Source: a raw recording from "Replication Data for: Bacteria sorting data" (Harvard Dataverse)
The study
A DLD device is a microfluidic array of pillars that sorts particles by effective size as flow carries them through. The deposit holds the videos and images of Group A Streptococcus taken inside device 1 and in batch. This species is non-motile, so movement is passive; whether the bacteria were alive is not recorded.

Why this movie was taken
It is one of several short clips of passages along pillar rows; others show two outlets and an outlet reservoir. The authors cropped it to about two rows, labelled 'first Dc' (inferred: the section with the first critical diameter). Flow runs left to right. Large fixed circles are pillars; small moving objects are inferred to be bacteria or clusters. Top: transmitted light (inferred brightfield), no fluorescent marker. Bottom: the same frames smoothed, with static background and pillar vibration subtracted; mid-grey means no change, dark and bright are optical contrast, and faint pillar outlines are artefacts. All 71 frames are shown, enlarged 2x, from a JPEG-compressed source. The file name says 40X; strain, flow rate, frame interval and scale are unknown. No stimulus is recorded.

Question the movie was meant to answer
What path does an object carried by the flow take relative to the pillar rows, and how is it oriented as it passes?

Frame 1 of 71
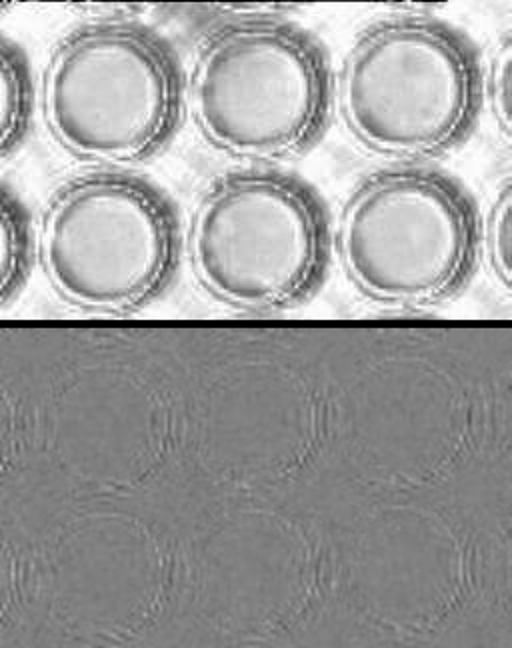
Group A Streptococcus (*Streptococcus pyogenes*) has spherical cells that, in other work, divide in successive parallel planes and often stay joined at their septa, so a single coccus, a pair and a chain differ in length but share nearly the same width. The species has no flagella, so drag from the fluid must carry and turn any bacterium here. The pillars split that flow into streams. In DLD generally, a particle whose effective radius fits within the stream next to a pillar slips between pillars and zigzags with the mean flow, whereas a larger one is bumped across streams and follows the tilted row. For a chain, effective size depends on posture: aligned with the flow it may sort by its width, while tumbling or lying crosswise it may sort nearer its length. The movie therefore probes both path and orientation, and through them how cell-chain shape influences sorting.

At present no bacterium can be identified between the pillars. The two rows rise very slightly downstream, consistent with a DLD tilt, and the lane between them looks empty; the background-subtracted view holds only residual pillar edges, which could hide a single coccus close to a wall. Neither flow nor cell viability can be judged from this frame.

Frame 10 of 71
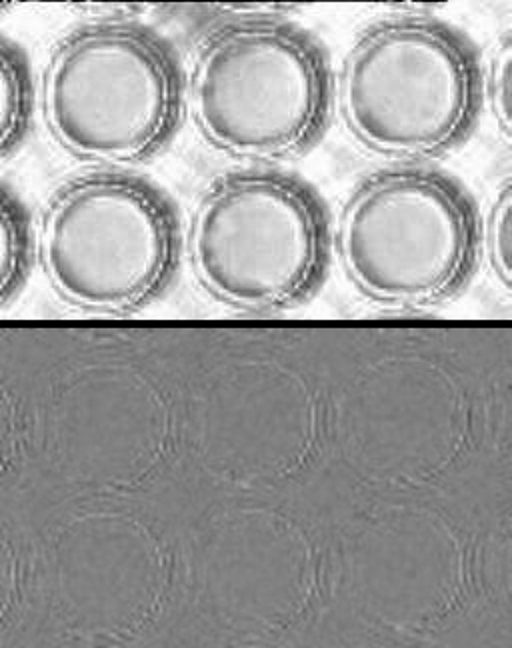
The flow is already moving through this lane, because a very faint small object, perhaps a single coccus or pair, creeps downstream before any clump arrives. It is barely above the residual pillar fringes in any one frame, but its position shifts consistently: it covers nearly a fifth of a pillar spacing between frames 2 and 10 and edges toward the upper row as it rounds the upstream shoulder of the third lower pillar.

Its slowness probably reflects its place in the flow. Fluid is held back at solid surfaces, so a small particle near a pillar wall, or near the floor or roof of the channel, is carried slowly even where the middle of the lane runs fast. Since streptococci cannot swim, its progress reports the fluid and not cell behaviour, and its identity as a bacterium rather than debris is a guess.

No larger chain or clump has entered, so supply to this stretch looks sparse. No cells appear to be building up on the pillars, so there is no sign so far of adhesion or clogging that would narrow the gaps.

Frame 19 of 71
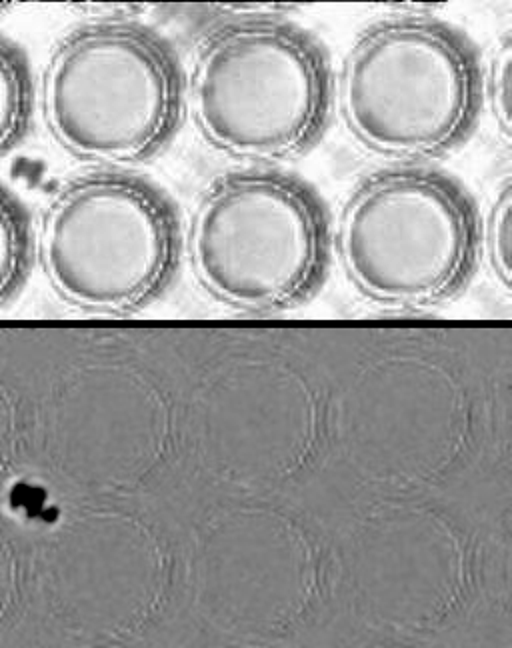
The flow has delivered a multicellular clump, most likely several joined streptococci. It enters the lane at about frame 13 and travels downstream, its steps shortening slightly to about a twentieth of a pillar spacing per frame as it reaches the wider space between pillar columns. That fits passive carriage by fluid that slows where the channel opens. It is lobed rather than a straight chain: a broad body with a smaller lobe, perhaps a coccus or pair, leading on the side nearer the lower row. Individual cells are not resolved, so a folded chain and an aggregate of short chains both remain possible.

The lobes keep their arrangement, with the long axis tilted about 36° toward the lower row, so the cells hold together and the clump is barely rotating. It has scarcely shifted sideways. Its crosswise extent looks comparable to the narrow gap just ahead, although optical fringes blur the walls, so posture could matter to its effective size there.

Farther downstream, the faint small object rides over the third lower pillar and moves fastest where the gap is narrowest, so the constrictions do speed the flow.

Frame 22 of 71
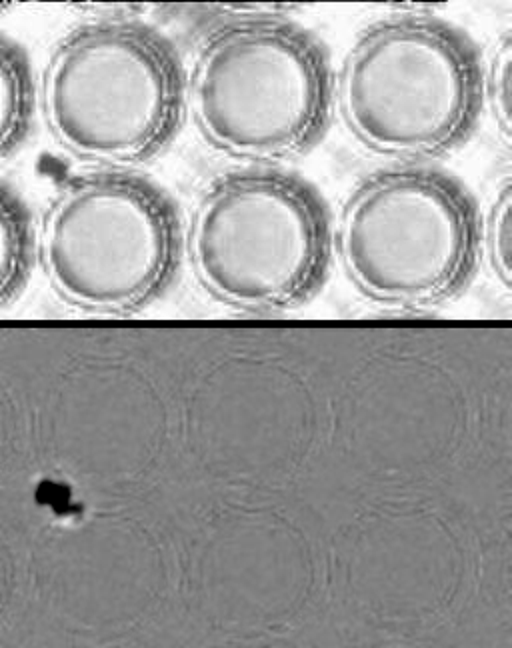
The clump is being funnelled into the gap between the first facing pair of pillars, and it edges toward the upper row as its leading lobe reaches the upstream shoulder of the lower pillar. The small lobe rises about twice as much as the body, so the clump is also starting to turn: its long axis swings from about 36° to 32° from the flow direction. Streamlines converging into the gap could lift and turn the leading end, and so could the lobe pressing on the pillar wall. The fringes hide whether they touch, so this is not yet proof of a bump.

The clump does not stall. Its steps lengthen slightly, which fits fluid accelerating toward the constriction and argues against the cells sticking to the pillar. The lobe looks thinner and blends into the body, but pillar fringes probably cause this rather than cells rearranging, and no cells separate from the clump.

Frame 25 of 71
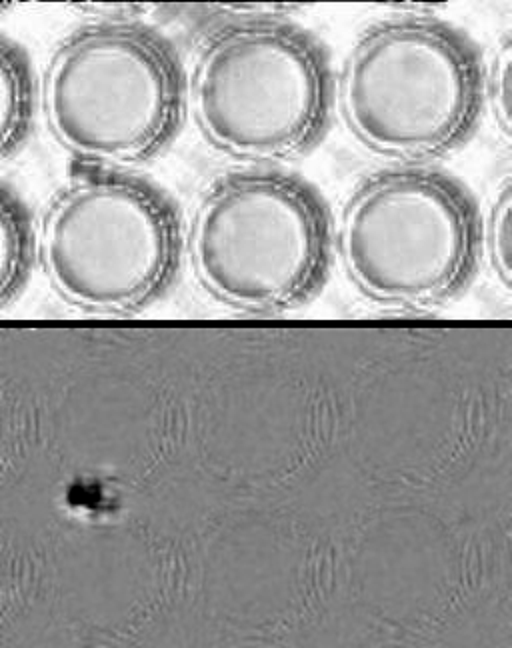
The clump is now entering the narrowest part of the gap, with its leading lobe about level with the pillar centres, and it is both speeding up and swinging into line with the flow. It moves a little farther in each successive frame, as expected where the same flow must run faster through a narrower space. Sticking or wedging should instead have slowed it.

Its long axis, about 36° from the flow in the open space, is now close to 22°. Body and lobe turn together, so the cluster rotates largely as a unit rather than bending at the lobe. Converging, accelerating flow tends to align elongated objects, and light contact with the lower pillar could add torque; aligned, the clump presents less of its length across the gap. Pillar fringes break up the outline, but overlap alone should dim it rather than swing it this far, so the turn is probably real.

The drift toward the upper row has nearly stopped, so most of the sideways displacement came at the gap entrance.

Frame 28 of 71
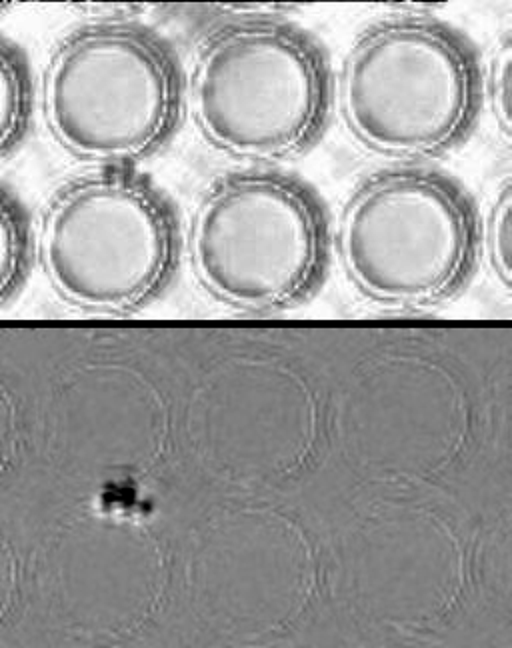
The clump is carried through the narrowest part of the gap without lodging: by frame 28 its body has just passed the line of pillar centres, and the smaller lobe is emerging on the downstream side, near the lower pillar. It is at its fastest here, roughly 40% quicker than in the open space before the pillars, and its steps have levelled off. The clump spans much of the visible gap yet shows no sign of stalling, so any wall contact is too weak to hold it.

The more aligned posture holds through the constriction, with the long axis still about 21° from the flow. Shear on either side may be nearly balanced, or confinement may be limiting rotation. The lobe stands out again at much the same distance from the body, so the cells remain joined and fringes probably hid it. Sideways drift is negligible.

The faint small object ahead has slowed again beyond the third pillar, which fits fluid spreading into wider space.

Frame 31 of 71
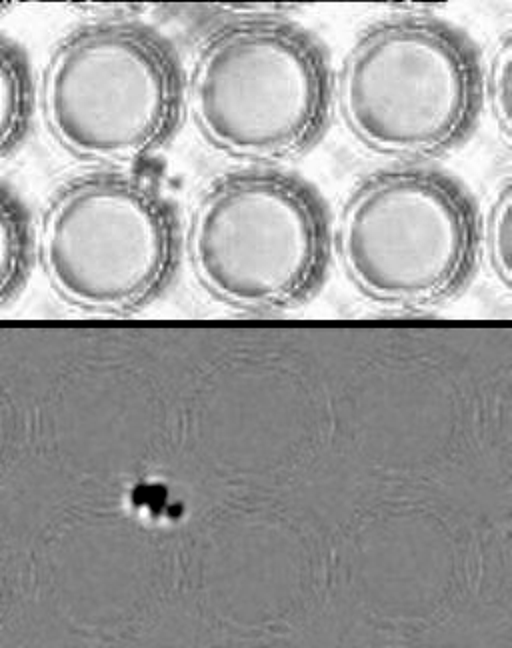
The clump has cleared the narrowest part of the gap and is moving into the wider space beyond, where it begins to slow and turn back across the flow. Its steps shorten a little, as expected when fluid spreads out, and the change is too gentle and smooth to suggest cells dragging on the pillar as they leave.

It edges back toward the lower row by roughly a fifteenth of its downstream advance, probably along streamlines fanning out beyond the pillars, which partly undoes the shift at the entrance. It is not a zigzag: the clump remains between the same two rows, and the lobe now heads roughly for the upstream shoulder of the next lower pillar.

The long axis opens again from about 21° to 28° from the flow while the lobe keeps its distance from the body. Diverging flow would turn the clump this way, reversing the alignment gained on entry. The passage has not broken the clump, which supports cells held firmly together, though their arrangement is unresolved.

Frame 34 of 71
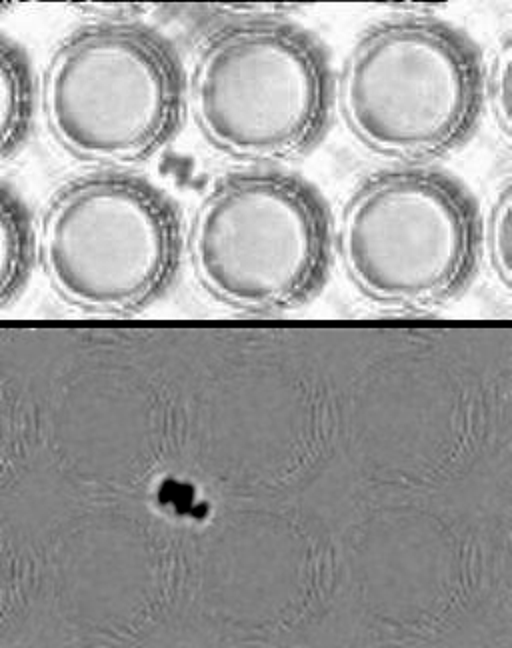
The clump is now in the open space between pillar columns, and it travels clearly more slowly than in the gap: its steps have fallen from about a thirteenth of a pillar spacing per frame to less than a seventeenth. Fluid that has spread across the wider channel would carry it this way, and no pillar lies close enough to the body for adhesion to be the likely brake.

The drift back toward the lower row has ended and may be starting to reverse, so roughly half of the shift gained at the first gap has been undone. That keeps bumping possible, but the clump has not yet been displaced by the second pillar, whose upstream shoulder its leading lobe is just reaching.

The long axis has swung back to about 34° from the flow, close to the posture before the gap, so the clump rocked and recovered rather than tumbling. Clear of the first pillars, the body looks like several joined lumps lying diagonally to the flow with the small lobe leading. This fits a folded or bent chain as well as an aggregate, since single cocci remain unresolved.

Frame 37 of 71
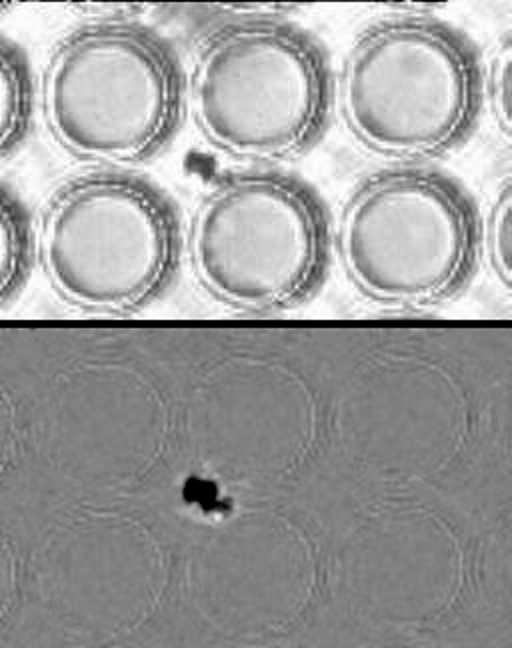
The clump is being steered into the second gap much as it was into the first: as its small lobe meets the upstream shoulder of the lower pillar, the cells edge toward the upper row again, by roughly an eighth of their downstream advance. Converging streamlines would carry any object in the upper part of this approach that way, and the lobe riding against the wall could add to it. That the shift recurs at successive lower pillars fits bumping along the row, but contact is hidden.

Downstream steps are at their slowest of this cycle and begin to lengthen at the end, with no stall that would suggest adhesion. The lobe rises about twice as much as the body, so the clump is starting to turn toward the flow again, its axis going from about 34° to 30°. This repeats the turn at the first gap at the same stage of approach, which makes a flow-driven rotation more likely than a chance fringe effect. The lobe is again thinned by pillar fringes, so I would not read that as loosening cells.

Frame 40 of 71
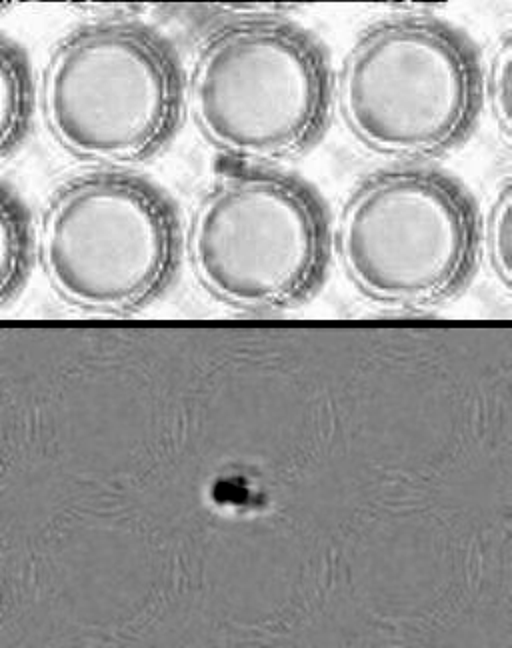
The clump is now entering the narrowest part of the second gap, with its leading lobe level with the pillar centres, and its cells swing strongly into line with the flow: the long axis goes from about 30° to 15°. Fluid accelerating into a constriction tends to align elongated objects, and the lower pillar pressing on the lobe could add torque. The more aligned posture reduces the crosswise extent the clump presents to the gap. Pillar fringes break up the outline, but the same turn at the same place in the first gap supports real rotation.

The clump also speeds up, each step longer than the last, as it did on entering the first gap, which argues against adhesion or wedging. It still rises toward the upper row, by roughly a twelfth of its advance.

The new patch beside the body near the upper pillar is probably fringe contrast rather than a detaching cell. Bumping remains plausible but unproven: with so slight a row tilt, even a zigzagging particle would cross a row only once in many pillars.

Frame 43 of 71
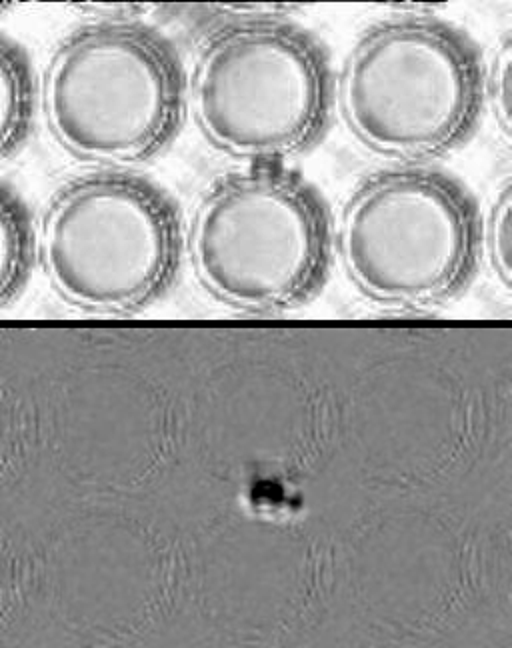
The clump passes through the narrowest part of the second gap at its fastest, without lodging. By frame 43 its body is just beyond the line of pillar centres and the small lobe is emerging beside the lower pillar. Each step is about half as long again as in the open space, so wall contact, if any, is too weak to hold the cells.

The closest alignment is already past: the lobe begins to dip toward the lower row relative to the body, and the axis opens slightly, from about 15° to 20°. Streamlines diverging past the pillar could rock the leading end this way. The clump nevertheless stays well aligned compared with its posture in the open space, and it is not tumbling. In the last frame it begins to ease toward the lower row.

The lobe keeps about the same distance from the body, so the cells have stayed joined through a second constriction. The clump is still between the same two rows, as bumping requires.

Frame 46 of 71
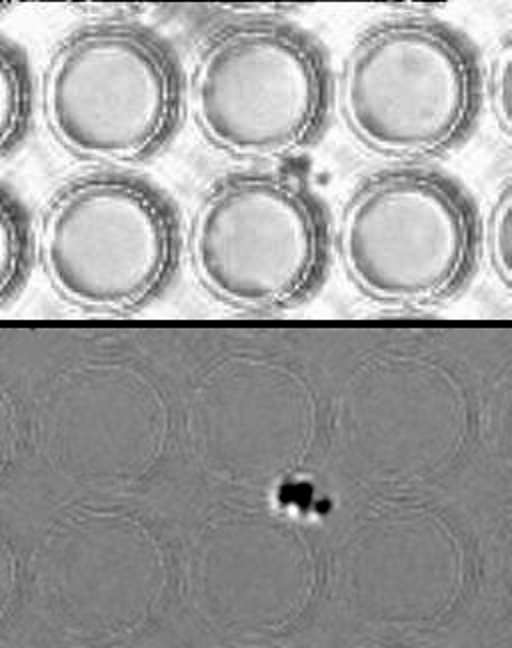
The flow is carrying the clump out of the second gap without wedging or holding it, and it slows as the channel widens: by frame 46 its steps have shortened by about a quarter. The body is leaving along the lower pillar's downstream shoulder, with the small lobe ahead in the wider space.

Body and lobe together ease toward the lower row by roughly an eighth of their downstream advance, more than after the first gap. Diverging streamlines would probably produce this, and it gives back much of the rise gained at the entrance without the clump leaving its lane. The long axis is opening only slowly, to about 22° from the flow, so the clump has not yet regained its open-space posture.

The lobe's spacing is unchanged and the patch near the upper pillar has faded, supporting fringe contrast rather than a shed cell. Remaining in this lane is compatible with bumping but does not prove it.

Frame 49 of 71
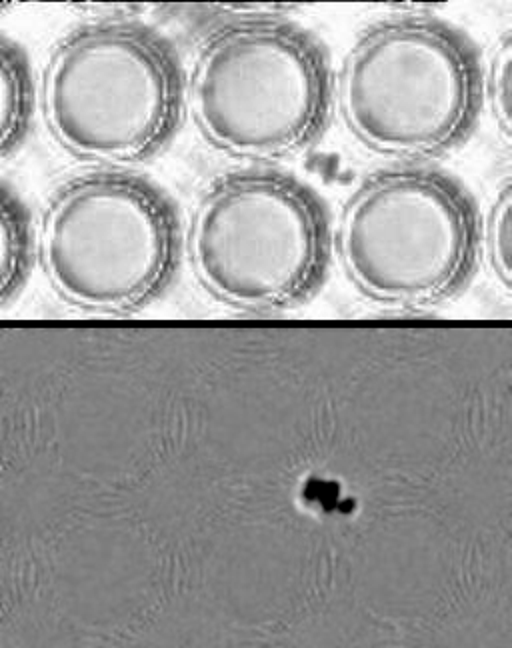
The flow has carried the clump into the open space beyond the second gap, where it again moves at the slow pace seen in the previous open space, only about two-thirds of its peak speed in the gap. This repeated fast-slow cycle marks the clump as a passive passenger of fluid that accelerates between facing pillars. The drift toward the lower row has ended after undoing most of the entrance rise, and the clump is already edging toward the upper row again as its lobe nears the next lower pillar. It still lies higher than at the same stage one pillar earlier, so it rises roughly with the tilted row. That fits bumping, but this short stretch cannot exclude a later zigzag.

The long axis swings back to about 28° from the flow, and the body again appears as joined lumps lying diagonally with the lobe leading. The lobe now looks connected to the body's lower side; fringes probably hid this join, so the change need not mean that cells moved closer. The recurring outline suggests that two constrictions neither tumbled nor rearranged the cluster. Whether it is a folded chain or an aggregate remains unresolved.

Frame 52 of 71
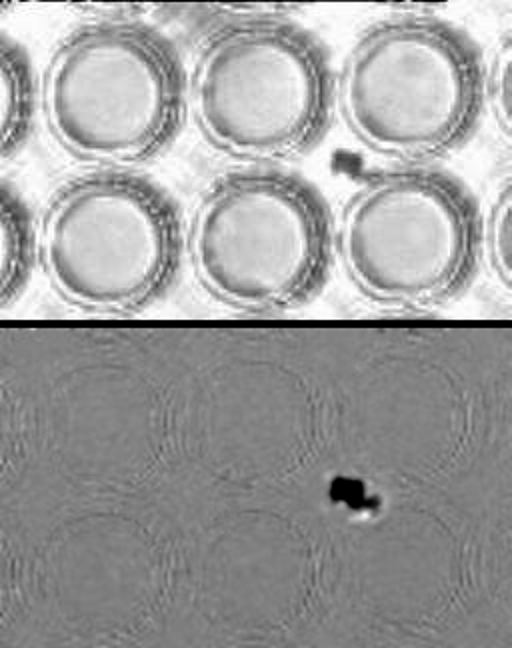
The flow brings the clump to the entrance of a third gap, where its small leading lobe overlaps the upstream shoulder of the lower pillar. The body advances in nearly equal, slow steps, so the cells neither stick nor wedge as they approach.

The shift toward the upper row is recurring, but gently: the clump rises by roughly a fifteenth of its advance, about half as steeply as at the same stage before the second gap. The lobe rises a little more than the body and the axis closes slightly, from about 28° to 26° from the flow. Converging flow or wall contact could be starting to lift the leading end, as at the earlier entrances; hidden contact keeps this from proving a bump.

The body also looks darker and blockier, its lumps less distinct. Without a matching change in overall length, this could reflect a small roll or change in focus; it need not mean that the cells have packed closer together.

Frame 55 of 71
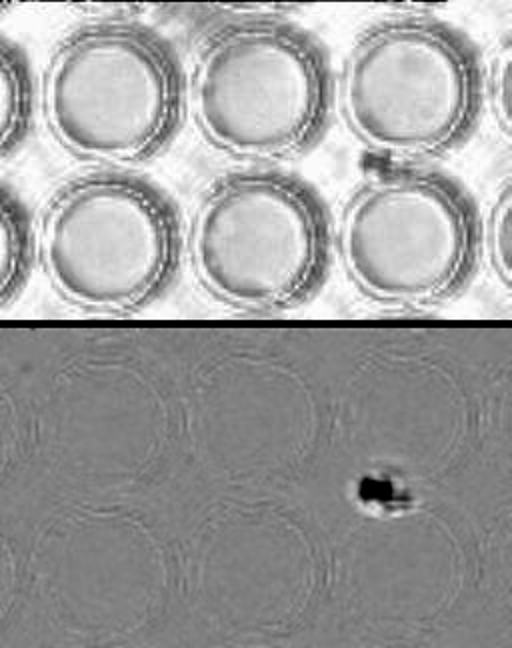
The flow draws the clump into the third gap, and its leading lobe comes about level with the pillar centres while the body is still entering. Its steps lengthen from frame to frame, repeating the speeding-up at the first two entrances, so the cells again neither stick nor wedge.

The clump keeps edging toward the upper row, by roughly a fifteenth of its advance, much as at this stage of the second entrance. That would fit bumping, though an object simply following a converging streamline could do the same.

The lobe rises more than the body, and the long axis swings from about 26° to 17° from the flow. A turn into line at a third successive entrance makes rocking driven by the constriction the best reading; pillar fringes thin the lobe here, but they should not tilt the whole outline. The faint patch returning near the upper pillar also recurs with position, so it does not suggest shed cells.

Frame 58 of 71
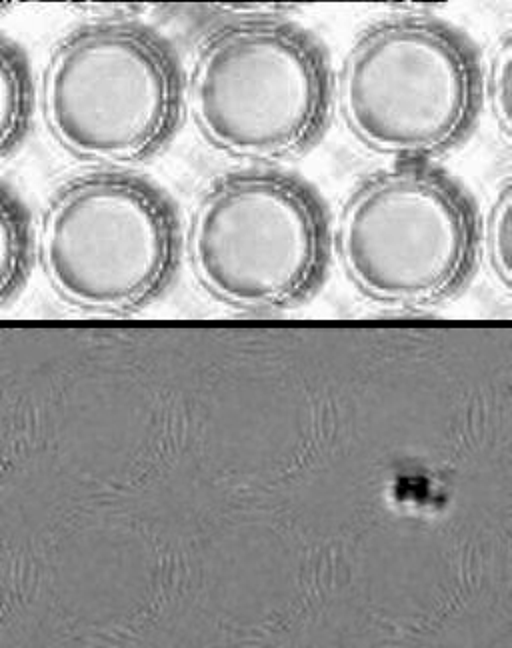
The flow carries the clump through the narrowest part of the third gap at its fastest, without lodging it. By frame 58 the body is just past the line of pillar centres and the small lobe is emerging beside the lower pillar. Its steps have lengthened to about one and a half times those in the open space, matching the second gap, so any wall contact is too weak to hold the cells. The lift toward the upper row finishes here.

The lobe dips toward the lower row again relative to the body, and the axis, closest to the flow at about 16°, opens to about 21°. The same sequence at the second gap fits rocking as streamlines converge and then diverge. No tumbling occurs.

The lobe stays attached at a similar spacing. The body now shows notched edges, as if lumps lay side by side, probably groups of cocci; because fringes overlap it here, this does not demonstrate rearrangement. Three gaps crossed in one lane remain compatible with bumping, but not proof.

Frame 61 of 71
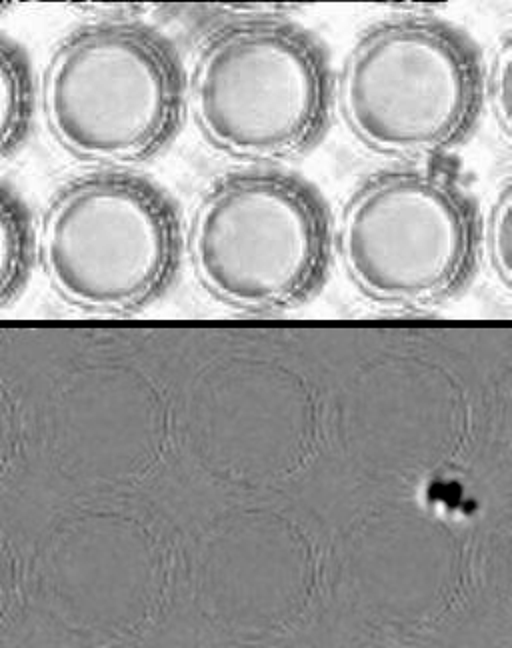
The flow carries the clump out of the third gap without wedging or holding it: the body leaves along the lower pillar's downstream shoulder, and the small lobe leads into the wider space. Its steps shorten steadily from their peak in the gap, which fits fluid slowing as the channel opens.

Body and lobe ease toward the lower row together, by roughly a sixth of their downstream advance. Diverging streamlines would probably produce this, as after both earlier gaps; it is no zigzag, since the clump is still in the same lane. The long axis opens from about 21° to 28° as it leaves, so the rocking recurs without tumbling.

The body's notched edges give way to rounded lumps as the pillar fringes fall behind, with the lobe still attached at a similar spacing. The cells have therefore held together through three constrictions, with no clear rearrangement.

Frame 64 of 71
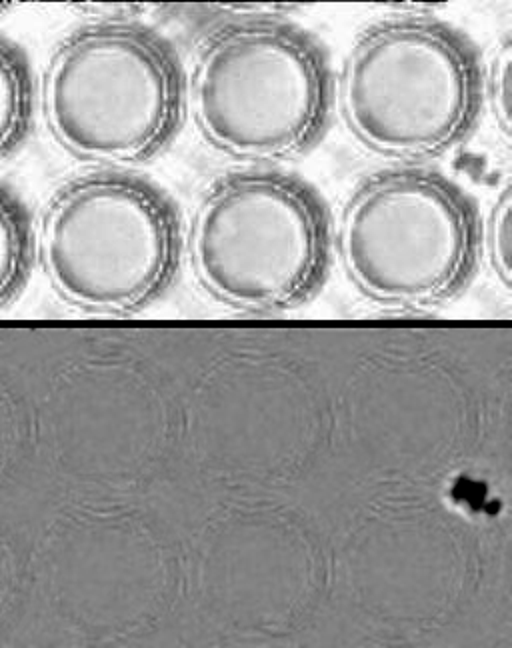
The flow has carried the clump into its third open space between pillar columns, and it is slowing: each downstream step is a little shorter than the one before, down to about two-thirds of its pace in the gap. Fluid spreading into the wider space would produce this, as in the earlier open spaces, and with the nearest pillar now behind the body, adhesion is a less likely cause. The drift toward the lower row has stopped after undoing most of the rise gained at the entrance. What remains of each lift is small, about the amount by which the pillar row itself climbs. That still fits bumping without excluding a later zigzag.

The long axis returns to about 33° from the flow as the lobe nears the next lower pillar's upstream shoulder. Clear of most fringes, the body again shows joined lumps lying diagonally to the flow. This posture has now returned after each gap, suggesting that the junctions between cells resist the shear here and that the rocking is reversible. Whether the clump is a folded chain or an aggregate remains unresolved.

